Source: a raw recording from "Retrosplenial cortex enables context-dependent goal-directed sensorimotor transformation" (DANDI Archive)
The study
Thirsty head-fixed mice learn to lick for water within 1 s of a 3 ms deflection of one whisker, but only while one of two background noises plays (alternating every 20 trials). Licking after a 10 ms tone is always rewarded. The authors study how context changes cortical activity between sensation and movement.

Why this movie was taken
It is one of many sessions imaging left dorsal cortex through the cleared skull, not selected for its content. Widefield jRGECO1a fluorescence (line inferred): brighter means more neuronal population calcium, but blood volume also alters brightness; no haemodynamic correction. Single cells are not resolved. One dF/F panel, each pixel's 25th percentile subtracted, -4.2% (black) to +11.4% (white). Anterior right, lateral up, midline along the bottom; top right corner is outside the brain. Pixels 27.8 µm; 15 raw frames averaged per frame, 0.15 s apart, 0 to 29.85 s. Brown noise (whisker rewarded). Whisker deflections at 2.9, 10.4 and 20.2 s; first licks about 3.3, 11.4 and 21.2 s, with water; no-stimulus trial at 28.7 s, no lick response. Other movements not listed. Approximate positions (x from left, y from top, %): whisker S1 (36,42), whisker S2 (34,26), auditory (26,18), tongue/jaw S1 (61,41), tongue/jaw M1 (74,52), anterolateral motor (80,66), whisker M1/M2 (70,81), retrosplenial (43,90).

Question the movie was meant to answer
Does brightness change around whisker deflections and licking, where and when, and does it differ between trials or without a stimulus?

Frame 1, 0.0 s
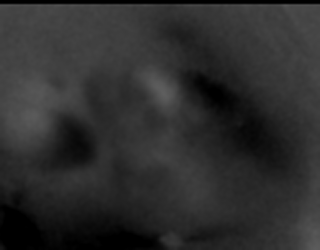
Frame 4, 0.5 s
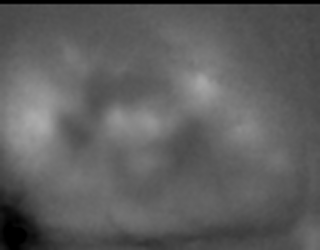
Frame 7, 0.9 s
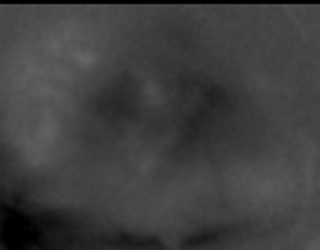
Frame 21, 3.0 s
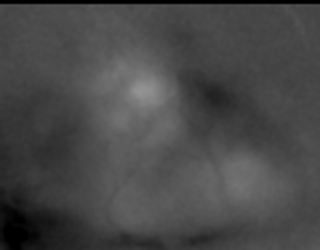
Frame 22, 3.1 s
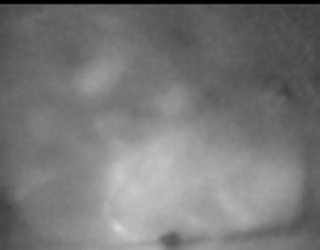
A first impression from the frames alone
A perioral S1 island stays active while both its posterior and anterior neighbours fall silent, in a layout that recurs. Frames: at 25.5 s, in the most widespread silence, one compact focus reaches about +3% while visual cortex and the tongue/jaw strip sit near the display floor. Nearly the same three-part layout (posterior dark patch, bright node, anterior dark strip) is seen at 2.5 s and weakly at 0.0 s. The node was near or below baseline 0.15 s before 25.5 s, so it switched on as its neighbours switched off. Inference: this is a preferred network pattern rather than a random wave. The node could have its own thalamic or respiratory/sniff/whisking drive that survives a cortical down state, or it could be a focal discharge with surround inhibition. Its small amplitude makes a pathological discharge less likely.

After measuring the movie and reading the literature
Lone bright face-touch patch in quiet mouse cortex
In quiet moments a millimetre-wide patch of touch cortex between the whisker and mouth areas briefly lights up while cortex around it is dark; this was seen in all five calcium clips (four mice), but no more often than scrambled versions of the same signals predict, and the patch usually goes dark too.

Two limits come first. The test that a special network pattern needs, more occurrences than covariance-matched surrogates, came out against it. No test of mechanism could be run: there is no video, respiration, pupil, electrophysiology or blood correction here.

What is seen: at 25.5 s a patch about 1.2 x 1.4 mm wide between whisker and tongue/jaw S1 reaches about +2.7% while posterior cortex and the tongue/jaw strip sit near the display floor. The same patch stands out at 2.4-2.7 s and weakly at 0 s: three episodes in this clip.

Could processing have made it? The patch rises 2.7% and falls 5.0% in successive frames, which a fixed per-pixel baseline cannot create; the one tdTomato mouse never steps by more than 0.7% there. Averaging 15 raw frames could merge a fast wave in the one-frame event at 25.5 s, less in the events that persist. Excerpting matters for frequency: five 30 s calcium clips cannot give a session rate.

The described sequence is not general. At 25.5 s the neighbours were dark before the patch lit, and it joined the silence one frame later. At 2.25 s it lit first and the strip darkened after.

Recurrence: an unguided detector found an island within 0.56 mm of this spot in 5 of 5 jRGECO1a clips (four mice) and 0 of 1 tdTomato; the full layout appeared in 3 of 5. But surrogates yield as many islands (22.6 against 22) and as many near the spot (11.5 against 13; in the four unselected movies 10.0 against 10). Nor is the patch spared: when both flanks are dark it is negative in 43 of 55 frames over five movies.

The simplest account, inferred, is a patch with large, fast fluctuations (95th-100th percentile of frame-step variability) in cortex whose areas enter silence partly independently.

Measurements against this reading: contrast exceeds surrogates here and in PB185, marginally in the second PB178 session, though not in PB188 or PB176; PB188 shows more layout episodes than surrogates (p 0.02-0.03); and this triplet outranks most random triplets in PB185 and PB188. A private sensory drive, or surround inhibition at 2.4 s, stays possible. Stimulus-locking was tested and not supported.

No passage found in the source paper describes it; its nearest analysis is pre-stimulus seed correlation. The nearest opened paper, PMC5401891, already states that slow waves in resting wakefulness can be locally restricted with neighbours in another state; recurring spontaneous S1 motifs are also in print. Only this site and layout are left as new.

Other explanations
R1. Perioral node with its own thalamic, sniffing or whisking drive that survives silence. Against: usually silent with its flanks (43 of 55 flank-silent frames over five movies); dark one frame after 25.5 s. For: position repeats in four mice; points (a)-(c) above; frames 16-19 last about 0.6 s. Untested: no video or respiration. About 12%.

R2. Focal discharge or activation with surround inhibition. Against: about 3% is below lick responses in the same ROI (4-5%, a check plot); flanks were dark before the node at 25.5 s; they also go dark without it. For: at 2.25-2.4 s the strip darkened after the node came on, and contrast is high. About 6%.

R3. Blood volume, motion or baseline subtraction. Against: +2.7 then -5.0% in successive 150 ms frames, a difference that no fixed per-pixel baseline can create; no islands in the tdTomato movie. Caveat: one control mouse, with stray-light artefacts at its edges. About 3%.

R4. Fast propagation smeared into one 150 ms average. Could contribute to single-frame cases (frame 171); less to frames 17-19 or PB185 56-57, which persist over frames. The un-averaged 100 Hz frames were not available. About 2%.

R5. Layout time-locked before the stimulus (frame 17 in both PB178 sessions is 0.5 s before it). 18 trials, five movies: island index -0.44 +/- 0.56 against -0.75 overall. About 2%.

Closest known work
Nearest: PMC5401891 (Shimaoka 2017; opened, passages read). Same: slow waves recur as a repertoire of motifs; its introduction states that slow waves occur in resting wakefulness and may be locally restricted, with neighbouring areas in a different active/inactive pattern. Differs: voltage imaging from anaesthesia towards awakening, events over at least 50% of cortex.

PMC7026117 (opened, passages read). Same: spontaneous depolarisations within limb and barrel S1 detected as recurring 'sensory motifs', also in quiet wakefulness. Differs: VSD, evoked templates, no dark flanks in the passages read.

PMC5328594 (Xiao 2017; opened, passages read). Same: recurring spontaneous mesoscale calcium motifs in awake mice; thalamic neurons tied to sensorimotor maps with depression epochs. Differs: spike-triggered averages.

PMC9722264 (Schwalm 2022; opened, passages read). Same: slow-wave-like activity can be rather local and occur in awake rest. Differs: propagation, not islands.

PMC12632314 (abstract only): induced ON/OFF periods in awake mice.

Left as new: only the particular site and layout (patch between whisker and tongue/jaw S1, dark posterior cortex and strip) in single jRGECO1a frames of task mice. Seven searches; no paper found with it.

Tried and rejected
Fixed three-ROI count against surrogates: no excess in the main movie (3 frames against 1.9-2.0, p about 0.3) or PB185 (p about 0.3); 0 in the second PB178 session and PB176; suggestive only in PB188 (3 episodes, p 0.02-0.03, uncorrected).
Whole-frame template match above r=0.6: no excess in any movie (main 4 against 2.9-3.0, p=0.35).
Random triplets: location preference in the main movie, PB185 and PB188 only.
Circular shift: node-on during flank-silence is rarer than with shifted traces (4 against 11.3 expected), the opposite of protection.
Quietest 30 frames: brightest point in the node disc 4 (main, PB185) or 2 (others) against 1.3 expected by area; many peaks elsewhere.
Stimulus-locking: none.
Counts depend on settings: full-resolution detector 25 islands, 16 near the node in 11 episodes; half-resolution, used for surrogates, 22, 13 and 10. Each clip is 30 s, so these tests have low power. The detector does find the visible cases (frames 17, 18, 171).

